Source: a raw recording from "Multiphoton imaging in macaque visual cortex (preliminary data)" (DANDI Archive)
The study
Visual cortex (V1/V2) of pig-tailed macaques was labelled with the calcium indicator GCaMP6s by a viral vector and imaged in the living animal by two- or three-photon microscopy at several depths, while gratings of varied direction and spatial frequency were shown.

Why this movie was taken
It is one recording of several, collected to measure visual responses; it was not chosen for what it shows and may be uneventful. Male macaque 132, 4 years old; AAV(PHP.eB)-CAG-GCaMP6s; three-photon (1300 nm), one plane 800 µm deep. The session is labelled "deep apicals" (apical dendrites), but no structure is marked in the frames. One grey panel: GCaMP6s fluorescence, brighter as calcium rises; fine flickering grain is noise. 201 frames, 0 to 59 s (clock estimated from the stimulus rhythm). A grating is shown for 2 s about every 3.8 s (12 directions, 5 spatial frequencies); onsets and identities cannot be aligned to frames. Two raw frames averaged per frame, then a running mean of 3, which blurs fast changes; 1.8 px smoothing; fixed contrast, gamma 0.8; no motion or bleaching correction. Scale not recorded; the picture may be rotated or mirrored.

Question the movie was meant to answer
Does fluorescence at this depth change while gratings are shown, and if so, where and when?

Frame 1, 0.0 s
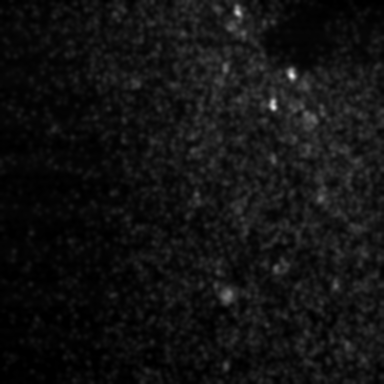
The tissue is a sheet of living macaque visual cortex about 800 µm down, where neuronal cell bodies sit in dense neuropil and, in primate cortex generally, apical dendrites of deeper pyramidal cells climb past toward the surface. A grating moving through a neuron's receptive field excites it most at its preferred direction and spatial frequency. Spikes, and in dendrites synaptic or regenerative depolarisation, then open voltage-gated calcium channels (and NMDA receptors at synapses). GCaMP6s binds that calcium and brightens, then decays over about a second or more, so responses to 2 s gratings should appear as slow rises and falls. The CAG promoter is not neuron-specific, so glia may also carry the sensor.

At this moment a few structures stand out from weak neuropil: several small, intense spots, probably apical dendrites cut across, though autofluorescent lipofuscin granules are possible, and a few larger, dimmer rounded profiles that could be somata. The nearly signal-free patch beside the brightest spots is probably a blood vessel, or the shadow of one above. The neuropil also fades toward one side, from uneven expression or light delivery. One frame cannot separate high calcium from abundant sensor; only change over time will show which structures are active.

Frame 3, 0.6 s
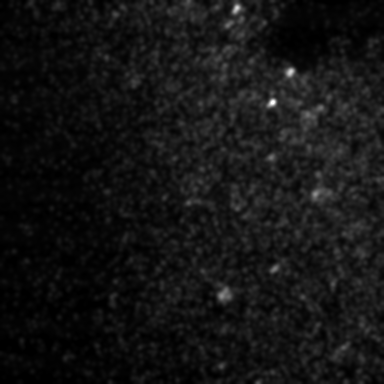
The neuropil is starting to gain calcium, and one cell-sized profile brightens with it. Averaged over the labelled tissue between the cells, GCaMP6s signal climbs about 10% in this half second, while the presumed vessel stays dark, so stray light is not the cause. A broad, smooth gain like this is what many axons, dendrites and synapses would give if driven together. Gratings do this to mouse V1 neuropil (PMC5519560), but stimulus timing is unknown here and spontaneous network activity would look the same.

The profile, on the better-labelled side below the brightest spots, goes from a faint point to a rounded patch with a bright edge, and its light above the surrounding neuropil nearly doubles. If it is a soma, a burst of spikes could load it with calcium at this pace. Focus could also contribute, and the running mean makes neighbouring frames share data, so the rise must persist to count.

The small intense spots and the distant rounded profile change little so far. The spots shift slightly together and change shape, as expected if pulse or breathing moves the cortex, so their altered outlines say nothing about calcium.

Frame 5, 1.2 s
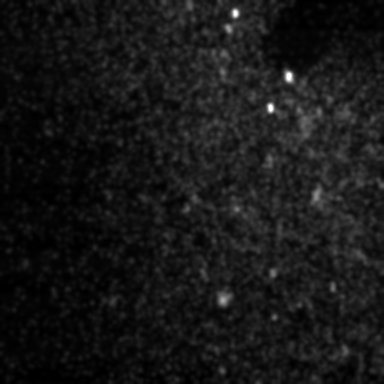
The broad calcium gain keeps building: the neuropil climbs another 10% or so and now stands about a fifth above its level at 0.0 s. The gain spans the labelled tissue and the vessel stays dark. A rise over about a second suits GCaMP6s reporting shared activity in many processes.

The cell-sized profile holds the light it gained, although it narrows to a streak, so tissue motion is smearing a signal that has not fallen. A somatic calcium rise during shared drive is therefore plausible, with a change of focus as the alternative.

The probable apical dendrites beside the vessel look more intense and compact. Sharpening alone would only redistribute their light, yet the larger one's total signal rises by more than half, so it either moves into focus or gains calcium. These spots shift together with the rounded profile farther from the vessel, which brightens by about a tenth, so cortical motion is certainly present. A brief rise in laser power could add to all of this, but the structures do not brighten in proportion.

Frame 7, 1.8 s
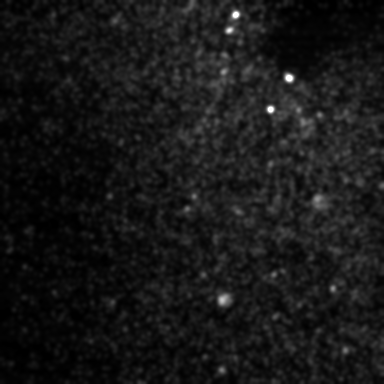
The neuropil has reached a calcium plateau, holding about a fifth above its starting level as activity and clearance come into balance. A plateau of this kind fits drive lasting a second or more, as a 2 s grating would supply, but no stimulus time is available to test that.

The distant rounded profile joins in, gaining nearly a fifth over this half second while its outline stays compact. It lies well away from the dendrites beside the vessel, which gain nothing in total light as they sharpen. That separates its gain from a simple common brightening, though movement in depth could affect each structure differently. A dimmer neighbour of the dendrites also strengthens, by focus or calcium.

The cell-sized profile is again a rounded patch with a bright edge, much as at 0.6 s. Its persistence at one site marks it as a probable, weakly labelled soma, perhaps with a bright process or granule against it. Its total light dips and recovers while it stays well above the level at 0.0 s, so motion changes how well it is resolved on top of a raised signal.

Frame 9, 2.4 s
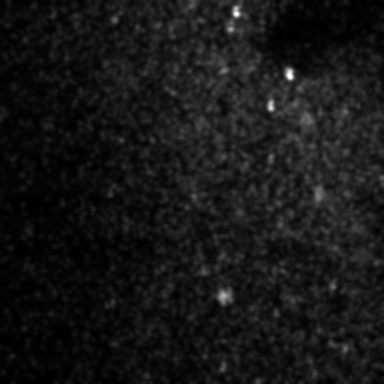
The neuropil stays near its calcium plateau, only a few per cent below its peak, while the cortex shifts again. Calcium entry has therefore not stopped across the tissue, or GCaMP6s has not yet had time to release it.

The distant rounded profile peaks at about 2.1 s, more than half as bright again as at 0.0 s, even as it moves and loses its smooth outline. Blur alone cannot add light, so it has either gained calcium or come better into focus.

The probable apical dendrites stay compact until about 2.1 s, then shift and stretch or split in two along the direction of travel. The running mean would superimpose two tissue positions like this, so their lower peak brightness need not mean that calcium is being cleared. The probable soma thins to a streak, as it did at 1.2 s, and loses about a sixth of its light. That could be early decay, or the same motion carrying it partly out of the focal plane. Breathing could drive such repeated shifts, though no physiological trace confirms it.

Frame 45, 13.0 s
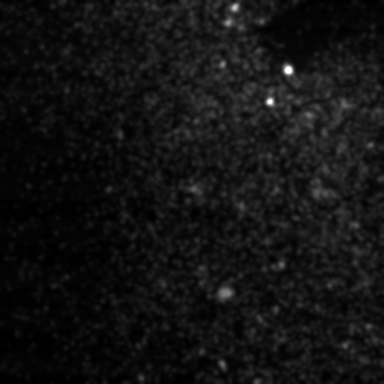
The broad calcium gain has ended, and a smaller one has come and gone, while two or three gratings were probably shown. The neuropil stays high until about 3.5 s, falls back near its starting level by 5.3 s, rises again by nearly a tenth to 10.6 s, and has lost that by 12 to 13 s. The first decay takes about 2 s, a pace that fits GCaMP6s after shared activity stops. The distant rounded profile and the probable soma fall over the same first decay, and the soma is bright again near 10.3 s, so cells and neuropil change together.

The tissue meanwhile shifts back and forth with a period of about 2.4 s, a plausible breathing rate. The neuropil changes far less at that rhythm than in these slow rises, so breathing does not explain them. The dendrites stretch or split near 12.1 s and are compact again by 13.0 s, about as intense as before.

The soma is clear at 12.1 s while the dendrites are smeared, then faint by 13.0 s when they are sharp. In-plane blur does not explain that. Calcium decay after the 10 s rise, or movement in depth, remains possible.

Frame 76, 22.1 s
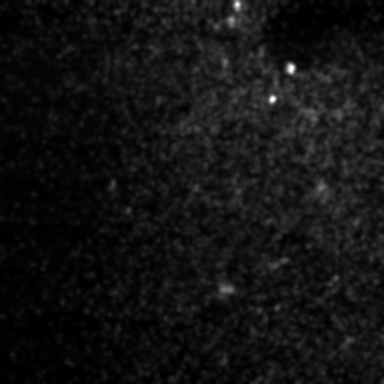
The cortex has passed through another broad calcium rise, and it also moves in depth. The neuropil is low near 14.5 s, climbs by about a quarter to a peak at 18.0 s, and has mostly decayed by 20 s. The distant rounded profile brightens by more than half between about 15 and 17 s, and the probable soma recovers strongly over the same rise. The smaller dendrite beside the vessel is at its faintest near 16.2 s, while the neuropil is climbing, so one change of focus or laser power does not easily explain all of them. Shared activity, visual or spontaneous, is the better explanation.

Depth movement is clearest later. The smaller dendrite dims by 20.9 to 21.2 s while still compact, then recovers by 22.1 s. A fainter neighbour peaks when that dendrite is weakest, and a thin process near the distant profile shows only near the positions at the start and end of this cycle. Such opposite appearances suggest structures tilting through the focal plane.

The soma is clear at 19.8 to 20.6 s, fades by 21.2 s and only partly returns, by motion, decaying calcium or both. A diffuse, cell-sized patch beside it, visible around 21.2 to 21.5 s, could be another soma entering focus or a weak transient.

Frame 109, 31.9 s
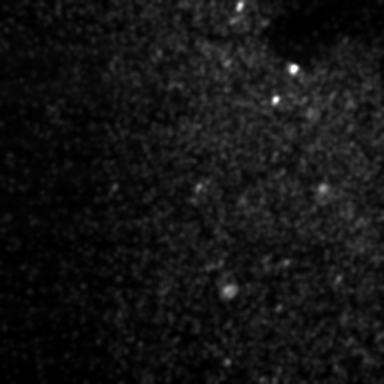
A new calcium rise is under way after a quiet stretch in which the neuropil stayed low, with only small bumps near 26 and 29 s. From 29.8 s the neuropil gains about 15% in 1.5 s, but not evenly. The weakly labelled side rises by about a quarter and peaks near 31.3 s, while the best-labelled area nearest the vessel has gained under a tenth and is still climbing at 31.9 s. Laser power would scale every area at once, so local differences in activity fit better.

The distant rounded profile keeps its compact shape and gains nearly half between 29.8 and 31.9 s. The probable soma is faint through most of the cycle, then about doubles and gains a bright core. Both could be sharing the calcium rise.

Focus also changes. Beside the vessel, the smaller probable apical dendrite weakens to about 30.4 s and is intense again by 31.6 s, while its fainter neighbour peaks near 30.7 to 31.0 s and then fades. The repeat of this exchange makes tilted processes crossing the focal plane much likelier than alternating calcium entry. The soma tends to brighten when the smaller dendrite does, so part of its gain is probably focus. The patch beside it does not clearly return.

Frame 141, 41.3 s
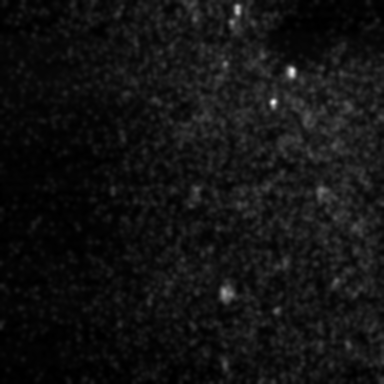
The cortex has gone through another slow calcium cycle. The neuropil decays to a low near 34 s, climbs gradually to a peak at about 39.2 s, some 15% higher, and drops back by 40.7 s. The latest part of the rise is again uneven: the weakly labelled side stands well above its level a second later, whereas the best-labelled side hardly differs. Shared but patchy activity fits this better than a change in illumination.

The probable soma is a full, cell-sized patch from 38.9 to 39.8 s, at the neuropil peak, and loses almost half its light by 40.4 s. A somatic calcium transient fits that timing. The smaller probable apical dendrite by the vessel is also intense then and also weakens as the tissue shifts, while its fainter neighbour peaks around 40.1 to 40.4 s, the exchange expected from motion through the focal plane. Calcium and focus therefore change together here and cannot be separated in the soma. It stays faint at 41.3 s as the dendrite begins to recover.

A diffuse patch beside the soma reappears faintly around 40.4 to 41.0 s, which modestly favours a second soma entering focus. The distant rounded profile changes little in this cycle.

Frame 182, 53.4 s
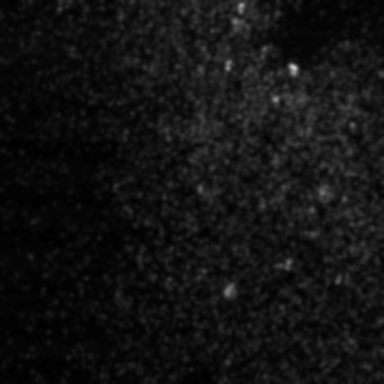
The neuropil has gained and lost calcium twice more, peaking at about 44.5 and 48.3 s, each time by roughly a tenth, and is near baseline by 50.4 s. About three gratings were probably shown since 41.3 s, so any could have contributed, but none can be assigned.

The 44.5 s rise gives the clearest hint of a cellular transient. A dim, cell-sized profile just below the dendrites more than doubles within a second and is back down by 46 s, while the smaller probable apical dendrite, a good marker of focus, stays strong. The distant rounded profile also rises, peaking near 45 s. The weakly labelled soma is already bright by 43 s and does not jump with them.

Later the plane seems to lie at a slightly different depth. The smaller dendrite fades through 51 to 53 s, and its larger neighbour dims only after about 52.5 s. The fainter neighbour peaks near 52.8 to 53.1 s as a short process near the distant rounded profile emerges. That profile loses half its light from 51.0 to 53.4 s. A shift in depth explains these opposite changes best, since the neuropil barely changes. The weakly labelled soma fills out slightly from 51.9 to 53.1 s but remains dimmer than in its earlier bright spells, so it is weak evidence for calcium.

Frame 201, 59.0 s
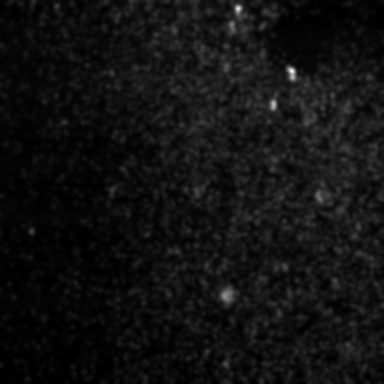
The cortex ends the recording in a quiet calcium state, still cycling through the focal plane, although one or two gratings were probably shown since 53.4 s. The neuropil falls to its lowest level near 55.5 s and recovers only a few per cent, so no broad rise like the earlier ones occurs here.

The smaller apical dendrite by the vessel nearly vanishes around 55 s, is smeared and faint at 56.6 s, and is intense by 58.4 to 58.7 s, while its fainter neighbour fades. The depth offset at 53.4 s was therefore not a lasting one-way drift. The weakly labelled soma, the profile nearer the dendrites and the distant profile are also weak near 55 s and partly recover, as focus would produce, though low calcium may contribute.

The soma changes from a filled patch around 57.2 to 57.8 s to a broken ring by 58.4 to 59.0 s, and the profile nearer the dendrites does much the same. GCaMP6s is typically excluded from the nucleus (PMC8060029), so the plane could be cutting both cell bodies at nuclear level. The dark centres are little deeper than noise makes elsewhere in the tissue, so this is only weak support for calling them somata.

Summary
In visual cortex, a preferred grating should make neurons spike or their dendrites depolarise. Calcium then enters and GCaMP6s brightens over hundreds of milliseconds, fading over a second or more. About 800 µm deep, the neuropil does brighten and fade in this way. Seven broad rises, of roughly 8 to 25%, peak at about 1.5 (lasting to 3.5), 10.6, 18.0, 31.3, 39.3, 44.5 and 48.3 s, and the tissue is quietest near 55 s. The weakly labelled soma and the distant rounded profile tend to brighten with the neuropil, most clearly in the first two seconds and near 16 to 18 s.

The cortex also moves. It oscillates about every 2.4 s, probably with breathing, by around half a cell-body width, and wanders slowly: one way until about 24 s, back by about 43 s, then partly out again. Near the presumed vessel, the smaller dendrite and its fainter neighbour exchange brightness around 21, 30, 40 and 57 to 59 s, as tilted processes crossing the focal plane would.

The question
Yes, fluorescence at this depth changes while gratings are shown, mainly as the broad neuropil rises listed above, but none can be assigned to a grating. They are not the breathing cycle, which modulates the neuropil by only about 1%. The vessel stays dark during the first rise, and the rises near 31 and 39 s are stronger on the weakly labelled side, so stray light and laser power are poor explanations. Slow depth changes may contribute. The neuropil rises do not recur at the 3.8 s stimulus rhythm, whereas the neuropil in two shallower recordings from this animal clearly does. Unequal responses to different gratings, spontaneous activity, or both could produce this. The larger dendrite has a weak rhythm near 3.9 s, a tentative lead because several structures were examined. The best isolated cellular candidate is the profile below the dendrites at 44.5 s. Stimulus onsets and the remaining trials are needed to decide.

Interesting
1. The neuropil rises together across most of the field, but the 31 s rise peaks first on the weakly labelled side and about a second later near the vessel. In mouse V1, neuropil responds reliably to gratings and also fluctuates coherently over at least 200 µm, more so under anaesthesia (PMC5519560). Confidence that the fluctuation is real is high; that it is visual, low. Aligning the stimulus log, with a blank-screen period and a calcium-insensitive marker, would separate visual drive, spontaneous activity and depth changes.

2. Pulse and respiration are known to move macaque cortex (PMC8211867), and about 25 cycles per minute fits breathing or ventilation. The slower wander may be vascular volume, brain pressure or instrument drift. The motion is certain and its causes are guesses. Respiratory and pulse recordings with a fixed reference would separate them.

3. The brightest spots stay brightest beside the presumed vessel, with intensity changes that partly follow focus. They could be sensor-rich apical dendrites, perivascular cell processes or lipofuscin. Confidence in dendrites is moderate at best. A depth stack would show whether they continue as processes, a vascular dye would confirm the vessel, and emission spectra or unlabelled tissue would reveal autofluorescence.

